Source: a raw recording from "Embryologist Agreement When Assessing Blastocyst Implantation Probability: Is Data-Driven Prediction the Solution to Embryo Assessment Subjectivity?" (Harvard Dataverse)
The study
Embryologists and a computer model graded these videos for implantation probability, and three embryologists gave Gardner scores; the paper concerns how far embryologists agree and whether data-driven prediction helps. There are no treatment or control groups. The grade and outcome for this embryo are not given.

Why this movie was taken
It is one recording of many, not chosen for any particular event, and may be uneventful. It shows one living human IVF embryo in a round culture microwell of a time-lapse incubator (EmbryoScope-type, inferred). Grey is label-free transmitted light at one focal plane, with no fluorescent marker, so parts outside that plane may be blurred or unseen. The large ring is the wall of the well. There are 473 frames about 15 min apart (slightly uneven), from 0.4 to 118.4 h on the instrument's clock; frame 100 = 25.1 h, 200 = 50.1 h, 300 = 75.1 h, 400 = 100.1 h. Clock zero is inferred to be insemination. Pixel size, insemination method and culture conditions are unknown; no stimulus is recorded. Corner labels were blanked, and the compressed video was shrunk to 360 px without registration. Abrupt whole-field changes of position, focus or brightness are probably from the instrument or dish handling.

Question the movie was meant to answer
How does this embryo's appearance change over about five days in culture, and what could an observer use to grade it?

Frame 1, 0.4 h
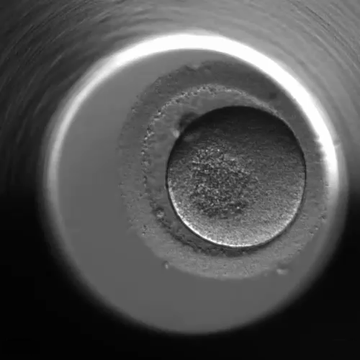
A single human egg, probably just inseminated, sits inside its zona pellucida, the glycoprotein coat that will hold the blastomeres together until hatching. The egg carries nearly all the mitochondria, mRNA and protein that will run the first divisions. In other human embryos, sperm-borne PLCζ sets off calcium oscillations that release the egg from metaphase II. It then sheds a second polar body, forms two pronuclei, cleaves from about day one, switches on its major genome wave around the 4- to 8-cell stage, compacts, and pumps fluid to make a blastocyst. The movie tests whether, and how punctually and evenly, this embryo does so, which is what graders score.

At present the egg is one smooth, round, uncleaved cell with no visible pronuclei, as expected at 0.4 h, though this cannot show that fertilisation has succeeded. Its organelles are unevenly spread: a coarse granular patch lies off-centre within finer cytoplasm, perhaps clustered mitochondria and smooth ER. A small, blurred body against the cortex in the perivitelline space is probably the first polar body, which would mark a mature egg. That space is wide and lopsided, and grains line the zona's inner face. No cumulus cells remain, so the egg was stripped, which fits ICSI but does not prove it.

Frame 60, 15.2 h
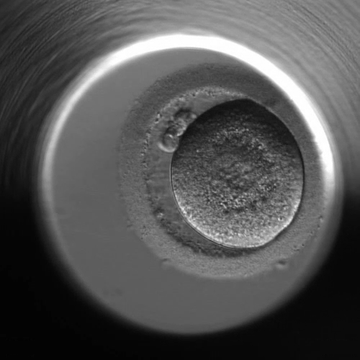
The egg has probably been activated and is reorganising as a zygote, though it is still one cell. Between 2.9 and 5.4 h the single perivitelline body gains neighbours, and by 15.2 h it is a lobed cluster against the cortex. This fits completion of meiosis II and release of a second polar body, but fragmentation of the first could also contribute.

The granular organelles move from their off-centre patch to the middle by 7.9 h, then spread outward, leaving a ring around a smoother core by 12.7–15.2 h. In other human zygotes, a sperm-centrosome microtubule aster and dynein draw the pronuclei together and organise the cytoplasm around them. The core may therefore hold pronuclei, but no paired envelopes or nucleoli are resolved, so normal two-pronuclear fertilisation is unconfirmed.

From 10.2 h the cell also loses its roundness, lengthening slightly and becoming angular near the zona, perhaps through uneven cortical tension or contact with the zona.

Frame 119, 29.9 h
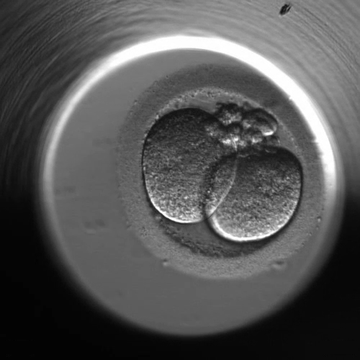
The zygote has completed its first mitosis, and the smooth core is now explained: by 17.6 h it resolves into two pronuclei pressed together, supporting normal fertilisation, although one focal plane could hide a third. Small bodies, probably nucleolar precursors, gather at their interface, most tightly at 23.4-24.1 h. In other human zygotes, chromatin gathers there with them, which may help the two genomes share out evenly.

One pronucleus is still faintly outlined at 24.6 h and both are gone at 24.9 h, so their envelopes have broken down. The cell loses its angular corner, consistent with mitotic cortical stiffening, and its granular ring disperses, probably as microtubules reorganise around the spindle, which is not visible here.

The cell elongates at 27.6 h and is two similar-sized, overlapping blastomeres by 27.9 h. Both times sit at the average for embryos that become usable blastocysts (pronuclear fading 24.8 h, two cells 27.2 h; PMC4074839). The first division is therefore on time.

Most fragmentation follows cleavage. At 27.9 h only the polar-body cluster lies beside the cells; from 28.1 to 29.1 h the surfaces at one end of their boundary turn irregular and small bodies collect there, probably cytoplasm shed by blebbing. Graders would weigh this against the even, punctual division.

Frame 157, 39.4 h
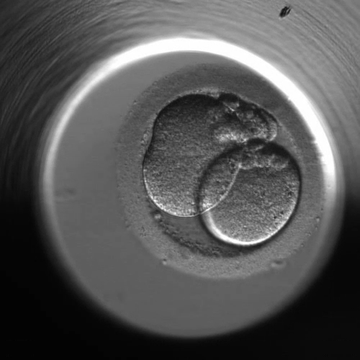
The two blastomeres have passed through their second cell cycle, and one is now starting to divide. After cleavage, the blastomere on the side away from the well wall rebuilt a nucleus, seen as a faint central disc from about 31-33 h and clearest at 37.1-37.4 h. At 37.6 h the disc is gone, so its envelope has probably broken down for mitosis. By 39.4 h that cell has lengthened to the zona, and its outer edge is notched, probably an actomyosin furrow set by the anaphase spindle. Its other side is hidden by the sister and fragments, so division is not yet complete.

The sister's nucleus is less distinct, but its darker central patch also fades at 37.6 h, and the cell becomes rounder and smoother in the same interval. Both cells have therefore probably entered mitosis together, although the sister shows no furrow yet. A shared maternal cytoplasm, split only one cycle ago, would help keep their clocks aligned.

The furrow comes about 11.5 h after the first cleavage, a usual cycle length (mean about 10 h, with wide spread; PMC4074839), so the embryo remains on schedule.

The fragments persist, some now overlapping the sister, with no obvious resorption.

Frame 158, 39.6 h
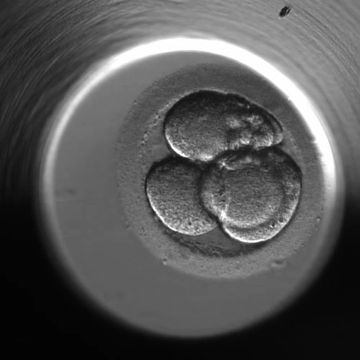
The furrowing blastomere has completed cleavage within one roughly 15-minute interval, so the embryo now has at least three cells. The notch has deepened into a cleft, and the two daughters have rounded away from each other. In animal cells generally, this speed reflects a contractile actomyosin ring, with membrane added as it closes; a thin bridge between the daughters could persist unseen. Fragments overlie one daughter and the sister hides part of the other, so their relative sizes are uncertain.

The sister has probably begun cytokinesis too, supporting the earlier suspicion of mitosis. An inner circular contour has appeared inside it, and its outline has become indented beside the neighbouring daughter. The contour may be a furrow seen nearly end-on, or two daughters stacked in depth, although an underlying neighbour could contribute. Division across the focal plane would be roughly perpendicular to the first cell's, an arrangement that often yields a tetrahedral four-cell embryo. Such near-synchrony would be graded favourably, but the fragments remain.

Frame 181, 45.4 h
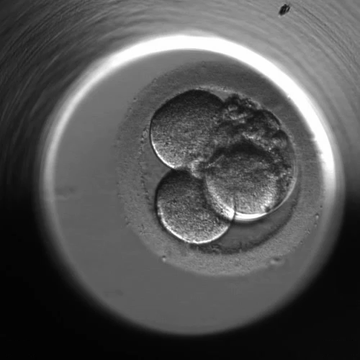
The embryo has reached a probable four-cell stage and is settling into its next interphase. The sister's inner contour is already two outlines by 39.9 h, an upper rounded cell and a deeper one bulging beside it, which supports cleavage across the focal plane. This second division therefore followed the first by about 15 minutes, closer than the average gap of more than two hours (PMC4074839), as expected if the two cells broke down their nuclei together. The cells shift most until about 42-43 h, then hold a compact, probably tetrahedral arrangement as they round up and adhere within the zona.

The daughter that had been elongated beneath fragments becomes rounder, leaving a broad fragment mass between it, the stacked pair and the zona. More fragments are visible than before, including small bodies at the central cell junction from about 42-43 h. Some were probably shed by blebbing during cytokinesis, but cell movement could also have exposed existing ones. They show no clear resorption, so graders would weigh lost cytoplasm against very close synchrony. Nuclei are probably re-forming, but none is convincingly resolved.

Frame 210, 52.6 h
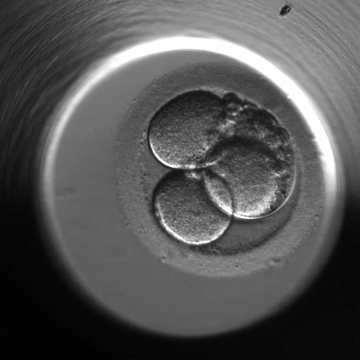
The embryo spends most of this interval in four-cell interphase, then its cells rearrange, probably as they approach the third round of division. From 45.4 to 50.1 h the blastomeres barely move, as expected while they copy DNA. The lower blastomere, on the open side away from the fragments, shows a faint central patch with a few grains at 48.9–50.1 h, perhaps its nucleus and nucleoli.

At 51.4 h that cell is briefly stretched and tilted; by 52.6 h it is round again, with finer, more even cytoplasm and no visible patch. This fits nuclear envelope breakdown and mitotic rounding, though pressure from shifting neighbours or a focus change could explain it. Its overlap with the stacked pair widens, and the upper blastomere now meets that pair along a clearer boundary.

No furrow is visible. About 13 h after the second cleavages, this is not an obvious delay. Fewer fragments show at the central junction, but they may be displaced or hidden, and the main mass persists.

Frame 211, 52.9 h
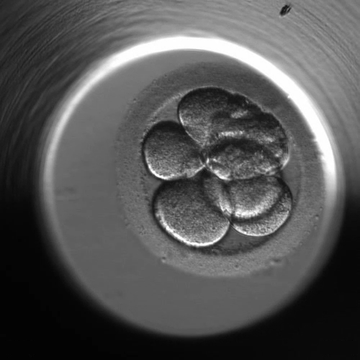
The embryo has abruptly entered its third round of cleavage, with at least two blastomeres dividing within about 15 minutes. The upper blastomere is split by a deep cleft into a rounded daughter on the open side and another partly hidden by fragments. The open-side daughter tapers to the central junction, where a bridge may persist, although small fragments there could look similar.

In the stacked pair, a new boundary crosses what was one broad outline, and the outer edge is notched where it meets the zona side. At least one of these cells has therefore probably cleaved, while the remaining inner arc suggests another cell at a different depth. The embryo likely has six or more cells, but overlap prevents a firm count.

The lower blastomere, earlier suspected of leading into mitosis, was not the first to cleave; it is now slightly oval without a furrow, perhaps in anaphase or merely pushed by neighbours. This near-synchrony, about 13 h after the second cleavages, is favourable. The fragments have been displaced over the new daughters rather than cleared.

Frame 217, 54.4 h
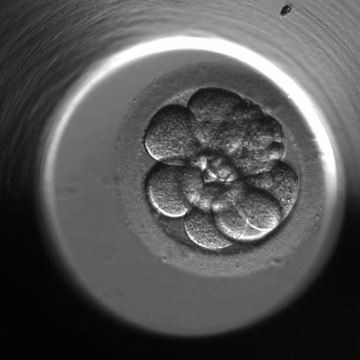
The embryo carries its third cleavage round through the remaining blastomeres and reaches about eight cells. The lower blastomere stays whole until 53.6 h, then is two separate, similar-looking daughters by 53.9 h. It was therefore probably still before anaphase at 52.9 h, and its earlier rounding and lost nuclear patch now fit mitosis better.

The former stacked pair keeps at least three bodies: a sharply outlined cell, a partner behind it along the zona, and another under the central fragments. The sharp cell is only about three-quarters as wide as an undivided four-cell blastomere, the size expected of a daughter. Between 54.1 and 54.4 h its neighbours' edges move across it, which looks like a new division, but its own round contour stays whole and the same size. This is therefore probably rearrangement after cleavage.

At least seven cells can be distinguished, and eight is plausible given those hidden by depth and fragments. The visible divisions span under two hours, closer together than is typical for this round, and eight cells by about 54 h would be on the early side (mean 62 h; PMC4074839). Small bodies gather at the central junction from 53.6 h, either shed during cytokinesis or pushed there.

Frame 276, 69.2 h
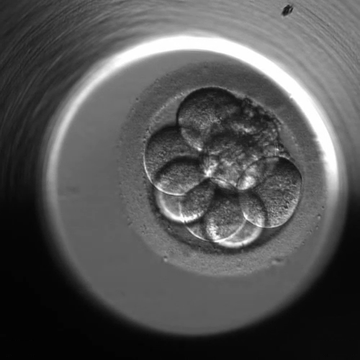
The embryo settles into a long interphase at about eight cells, with no further division evident. Most rearrangement comes before 56.9 h and is nearly finished by 59.4–61.9 h, as the new daughters round up, slide over one another and find stable contacts. After that they barely move, probably while copying DNA. In other human embryos, the major wave of genome activation falls around this stage, as stored maternal mRNA is cleared, but nothing here shows it directly.

Seven large outlines can be followed: six around the edge and one centrally beneath fragments, where an eighth could hide. The lens-shaped areas between them are overlaps of neighbours at different depths, not extra small cells.

At 69.2 h the cells remain rounded with sharp boundaries, so compaction, which needs E-cadherin adhesion and cortical contractility, has not visibly begun. That is not yet late. The fragment mass persists on the side facing the nearest well wall and still covers the central cell, so it remains the main grading weakness.

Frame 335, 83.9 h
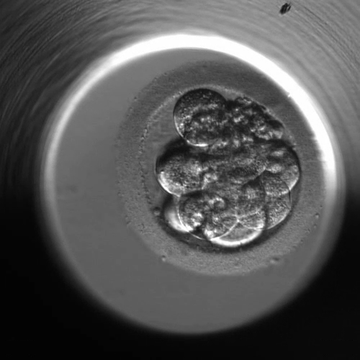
The embryo ends its long interphase with a fourth round of cleavage, then probably begins to compact. The blastomeres stay still until about 71.7 h and shift closer by 76.4 h. Divisions begin at about 77.7-77.9 h on the open side and in the centre, reach the large cell nearest the well wall by about 79 h, and continue to about 80.7 h. The embryo now has more than eight cells, though overlap prevents a count. This cycle lasted about 24 h, against about 13 h before. A lengthened cycle around genome activation would fit, but checkpoint delay is also possible. The round is also more spread out than the third, so the cells' clocks are drifting apart. Small round inclusions, perhaps early vacuoles, show in one or two cells from about 77 h.

From 81.4 to 83.9 h central boundaries blur and the main mass draws away from the zona on its open side. This suggests E-cadherin adhesion and cortical actomyosin are flattening cells together, although fragments and overlap also obscure borders. Compaction is incomplete, since peripheral cells still bulge.

A rounded cell, now coarsely textured, sits with the fragment mass across a cleft from the rest. It may become excluded, which would reduce the cells available for a blastocyst, or it may join later.

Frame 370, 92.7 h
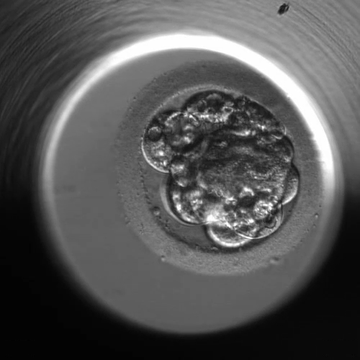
The embryo compacts into a morula, but only part of it takes part. By 85.4 h most boundaries in the main mass have blurred, and by about 88 h it has drawn in to a narrower, tighter body, strengthening the earlier reading of E-cadherin adhesion and cortical actomyosin contraction. A smooth cell bulging from its lower edge loses that bulge abruptly between 87.4 and 87.7 h, by dividing, being drawn in or slipping beneath the mass. This timing is usual, and incomplete compaction is common: over half of the morulae in one time-lapse series left cells out (PMC9883889).

From 89.7 h the mass broadens again and rounded cells bulge at its edge, perhaps from divisions or partly relaxed contacts. At 92.7 h a more even central area lies beneath a curved boundary. This could be the start of cavitation, where outer cells pump sodium and water follows behind tight junctions, but overlap could look the same and no clear cavity is present.

The separate cell beside the fragments stays outside. It stays coarse, then fills with round vesicle-like contours from about 88.9 h, suggesting vacuolation or degeneration, though division or overlying fragments remain possible. Smooth cells opposite also remain uncompacted. Graders would mark down this partial compaction, which could leave fewer cells for the blastocyst.

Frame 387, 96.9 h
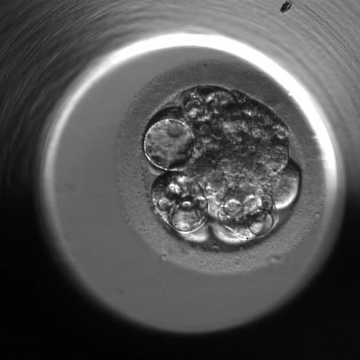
The embryo stays in partial compaction, while several cells at its edge fill with fluid instead of joining the main mass. The excluded cell beside the fragments holds a smooth round vesicle by 93.4-93.9 h. At 95.2-95.9 h a thin-walled sphere lies inside it, with coarse cytoplasm pushed into a crescent at one side, and by 96.2-96.9 h the sphere nearly fills the cell, about a third as wide as the egg was. An origin inside the cell suggests a giant vacuole formed by smaller ones fusing and taking up water, perhaps in a cell losing ion control. A separately pumped cavity is less likely.

The neighbouring open-side cell also becomes a rounder body by 96.2-96.9 h, packed with circular contours, and more lie across the mass near its lower edge. These are probably vacuoles, although small early cavities or overlapping fragments could look similar. In other human embryos, vacuoles appearing this late go with fewer blastocysts, and keeping affected cells out of compaction goes with less mosaicism (PMC9627164).

The central mass stays granular and no shared blastocoel opens, which weakens my earlier suggestion that cavitation had begun there at 92.7 h. Vacuolation and excluded cells would lower the grade.

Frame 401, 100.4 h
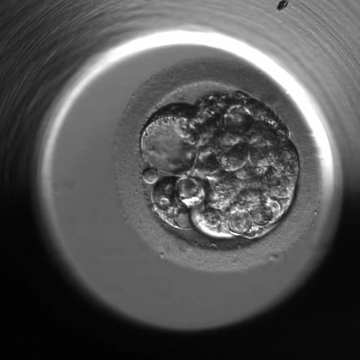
The embryo is compacting further by drawing in cells that had stayed out. The smooth cell nearest the well wall loses its separate bulge between 97.4 and 99.2 h, and a thin-walled bulge beside it flattens into a shared outer contour by 99.9 h. Spreading of E-cadherin contacts, with outer cells sealing and polarising, would explain this; my earlier concern that these smooth cells would stay excluded now looks wrong.

The smooth sphere keeps enlarging gradually, by roughly a tenth in width, with granular cytoplasm displaced to its rim. This is real fluid accumulation rather than a focus effect, makes simple lysis less likely, and fits a vacuole still growing inside its cell; a small cavity fed by ion pumping is not excluded. A thin boundary still divides it from the mass. A small body beneath it, already faintly present at 96.9 h and probably a bleb or fragment, stands out clearly from 98.7 h.

By 99.9-100.4 h, rounded contours appear through the mass, perhaps cell borders, vacuoles or small cavities. The vesicle-filled cell is partly overlapped but still distinct, and no clear shared blastocoel exists.

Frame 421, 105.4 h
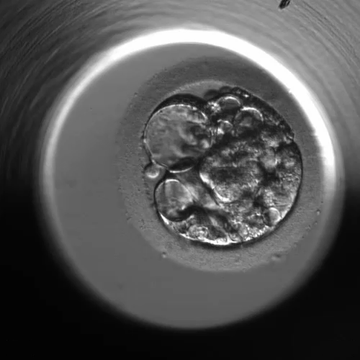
The embryo is probably starting to cavitate and becoming an early blastocyst. Dark gaps appear between the central cells by 102.9–103.7 h, and a granular clump stands apart from its neighbours by 104.7 h. At 105.4 h a smooth, clear space separates this clump from the open-side rim. In other mammalian embryos, outer cells pump sodium with Na⁺/K⁺-ATPase, water follows, and tight junctions hold the fluid in; pressure then opens gaps between cells, which merge. The clump could become inner cell mass, but its cell identity cannot be told here.

The vesicle-filled cell collapses to thin-walled compartments against the zona by 102.2 h, then rounds up again. The deep cleft beside it closes by about 103–104 h, and by 105.4 h it shares a continuous outer contour with the main mass, perhaps as part of a sealing epithelium. My concern that it would stay excluded is weakened.

The large sphere remains separately bounded, and fragments or vesicles persist at the rim, so the grade is still uncertain.

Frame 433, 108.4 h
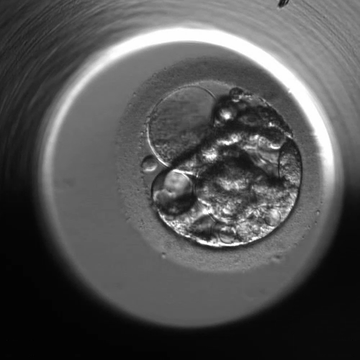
The embryo's first clear space collapses, so cavitation has started and then failed for now. The space beside the central clump widens steadily to 106.2 h, then shrinks sharply by 106.4 h, within one roughly 15-minute interval, and is largely closed by 107.4 h. In the same step the outer wall between the sphere and the vesicle-filled cell pulls back from the zona, and the cell draws in. So sudden a loss suggests a seal giving way, with fluid leaking out faster than Na⁺/K⁺-ATPase can draw it in. In other human blastocysts, collapse is thought to reflect failing pumps or junctions in the outer cells (PMC10546075). Cells shifting through focus are less likely, because the outline retreats too. By 108.4 h a smaller clear gap opens on the well-wall side, bordered by a lens-shaped rim cell that could be flattening into trophectoderm.

The large sphere does not collapse with the space, so it is a separate compartment. It clears from about 106.4 h, then swells to the zona by 107.9-108.4 h as a thin-walled, nearly uniform body, probably still taking in water.

The neighbouring vesicle-filled cell again has its own complete outline, with rounded compartments inside, so my reading at 105.4 h that it was joining a sealing epithelium looks doubtful.

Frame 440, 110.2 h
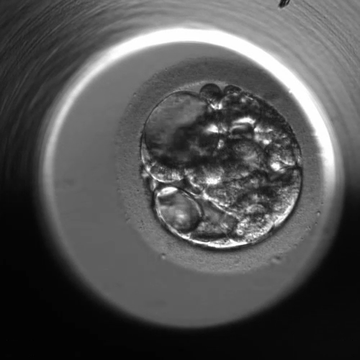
The large clear sphere briefly draws in, refills and becomes wrapped by granular cytoplasm, so its separation from the main mass is less clear. Its wall and contents deform from about 108.9 h. Between 109.2 and 109.4 h its wall pulls away from the zona within one interval, then reaches it again by 109.9-110.2 h. A brief rupture and resealing, or squeezing by neighbours, would explain this, though a shift in depth could contribute.

The diagonal cleft that set it apart blurs by 109.4-109.7 h, and by 109.9-110.2 h granular cells curve around its inner side, with a second thin contour between it and the zona. Spreading outer cells may be enclosing it, or its wall may have opened into the mass; no opening is resolved. Refilling within an hour makes a simply dying cell less likely, but does not exclude it.

The well-wall gap closes by about 109.4 h, while an angular clear space opens between the mass and the opposite rim by 109.7 h. This shifting fits leaky, unstable cavitation, though a flattened cell could occupy the new space.

The vesicle-filled cell becomes a smoother oval with fewer partitions, probably as vacuoles coalesce. It remains separately outlined, so graders would still see a disorganised early blastocyst.

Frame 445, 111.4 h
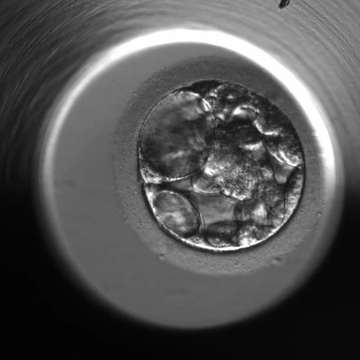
The embryo is now cavitating more convincingly, with fluid held in several compartments at once. A clear space opens beside the vesicle-filled body by 110.7 h and widens steadily to 111.4 h, while a smaller triangular gap on the well-wall side appears by 110.4 h and persists. Fluid entry is probably outpacing leakage as tight junctions improve, so these gaps could merge into a blastocoel. Thin partitions still cross or border the larger one.

Between the spaces, granular cells gather into a sharper-edged central clump, a possible inner cell mass. Cells along the zona thin in places, as trophectoderm would, and the outer contour becomes smoother and slightly wider. Rounded fragments near the sphere flatten against the zona by about 110.9 h, consistent with rising internal pressure.

The large sphere regains a continuous curved boundary from 110.7 h, so my suggestion that it was opening into the mass is weakened; the granules across it may lie above or below. The vesicle-filled body also remains separate.

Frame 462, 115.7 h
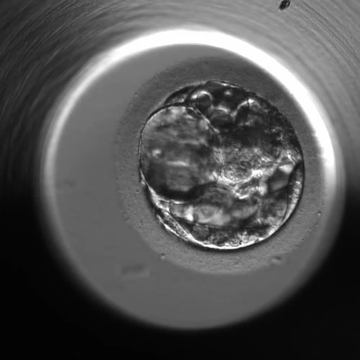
The embryo reaches a small peak of swelling, then loses some of it and redistributes its fluid instead of opening one large blastocoel. Its outline widens until 111.9 h, stretching the zona about 2% since 110.2 h, then steps inward by 112.2 h and stays smaller, with the zona nearly back to its former width by 115.7 h. The zona recoils elastically once pressure falls, so fluid was probably lost through an imperfect seal, though cell contraction could have squeezed it out.

The clear space between the vesicle-filled body and the clump is broad at 112.2 h, then narrows as that body widens and loses its round outline from 113.4 h. By 114.9 h a thin curved wall crosses the area, and by 115.7 h elongated, smooth compartments fill it. The body has probably ruptured, fused with neighbouring fluid or spread, although cells sliding in depth could contribute.

Beneath it, a granular cell flattens into a thin spindle along the zona by 114.9-115.7 h. With the persistent crescent cell on the well-wall side, this suggests trophectoderm spreading.

The large sphere shifts away from the fragments, leaving a narrow crescent beside the zona. Its inner boundary, complete at 114.9 h, blurs by 115.7 h, so fusion with the mass is again possible but unproven. The clump also loses its sharp edge, weakening the inner cell mass reading. The zona has not visibly thinned.

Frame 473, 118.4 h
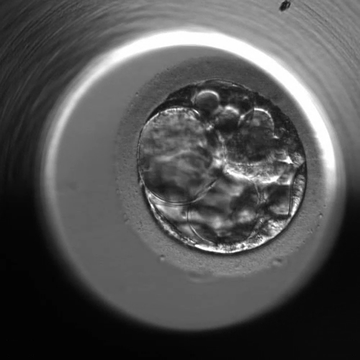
The embryo ends the recording swelling and shrinking in pulses, with its fluid divided among thin-walled compartments rather than in one open blastocoel. Beside the large sphere, a rounded vesicle emerges by 116.2 h and grows through 116.9 h as the whole embryo widens. Both then shrink or blur by 117.2-117.4 h, recover to their widest at 117.9 h, and shrink again by 118.2-118.4 h. The zona follows: about 3% wider at 116.9 h than at 110.2 h, 1.5% at 117.2 h, 4% at 117.9 h and 2% at 118.4 h. Slow swelling with sudden recoil fits ion-driven water entry building pressure until a junction leaks, or contraction of the outer cells; a focus change alone would not stretch the zona. The sphere keeps a sharp boundary against the vesicle, so my suggestion at 115.7 h that it was fusing with the mass looks doubtful.

The central granular cells regain a smooth, curved edge against the fluid by 116.7 h, then flatten into a broad band, partly restoring the inner cell mass reading. Thin cells line the zona opposite, probably trophectoderm. The zona has not visibly thinned, and there is no hatching.

Graders would probably see a late, disorganised early blastocyst: early divisions were punctual and synchronous, but fragments, vacuole-like bodies and unclear lineages weigh against it. Implantation potential cannot be read from this.

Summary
A human egg builds a blastocyst by dividing maternal cytoplasm without growth, switching on its own genome, gluing its cells together, then pumping fluid between them. This egg probably formed two pronuclei, resolved by 17.6 h and gone by 24.9 h, and was two cells at 27.9 h, close to published averages (PMC4074839). Fragments gathered just after that cleavage. Both cells lost their nuclei at about 37.6 h and divided within about 15 minutes of each other (39.6-39.9 h), and the third round carried the embryo to about eight cells between 52.9 and 54.4 h. A cycle of about 24 h followed, ending in divisions from 77.7 to about 80.7 h. That pause fits genome activation, which the movie cannot show.

From about 81 h borders blurred as cells compacted, probably through E-cadherin and actomyosin, but some stayed out. Peripheral cells filled with vesicles from about 89 h, and one grew a large smooth sphere from about 95 h. Clear spaces opened from 102.9-105.4 h, collapsed abruptly at 106.2-106.4 h, then reopened. The embryo later swelled and recoiled at 112.2, 117.2 and 118.2 h, as expected if ion-driven water entry competes with leakage. By 118.4 h thin cells lined the zona and granular cells formed a band, but fluid remained compartmented. The zona had stretched by about 4% at most and had not visibly thinned.

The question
The movie answers this partly. The embryo changes from one cell (0.4 h) to a probable four-cell stage (39.9 h), a partly compacted mass (83.9 h), an unstable early cavity (105.4 h) and a disorganised early blastocyst (118.4 h). Two other recordings from this set already had one expanded cavity at 107 h. An observer could grade pronuclei, division timing and synchrony, fragmentation, completeness of compaction, and cavity expansion. The early divisions look favourable; the persistent fragments, excluded or vacuole-like bodies and divided, leaking cavity do not. Exact cell counts, inner cell mass and trophectoderm quality stay uncertain in one focal plane, so a Gardner score would be tentative. With no outcome given, implantation potential cannot be judged.

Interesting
1. The large sphere forms inside a coarse, excluded cell, pushing its cytoplasm into a crescent at 95.2-95.9 h. Its width grows about 1.75-fold between 96.2 and 118.4 h, roughly a fivefold rise in volume if round. A giant vacuole is the best reading; a dying cell taking up water or a separate pumped cavity remain possible. I am confident it gains fluid, moderately so of its origin. Membrane and viability dyes, with ouabain to block Na⁺/K⁺-ATPase, could separate these in donated research embryos.

2. The embryo swells over hours and shrinks within about 15 minutes, and late on the zona stretches and recoils with it. Movement is therefore real, but leaky junctions and contraction of outer cells could both cause it, so confidence in leakage is moderate. Three-dimensional imaging with an extracellular tracer, followed by ZO-1 staining, would test this.

3. The excluded cell was beside the fragments at 83.9 h. Fragments may block adhesion, or the cell may be chromosomally abnormal; in other embryos, keeping vacuolated cells out of compaction goes with less mosaicism (PMC9627164). The association is visible; causation is a guess from one embryo. Scoring exclusion against fragment position across the 143 recordings would test the association, and single-cell sequencing of excluded cells in donated embryos the second idea.

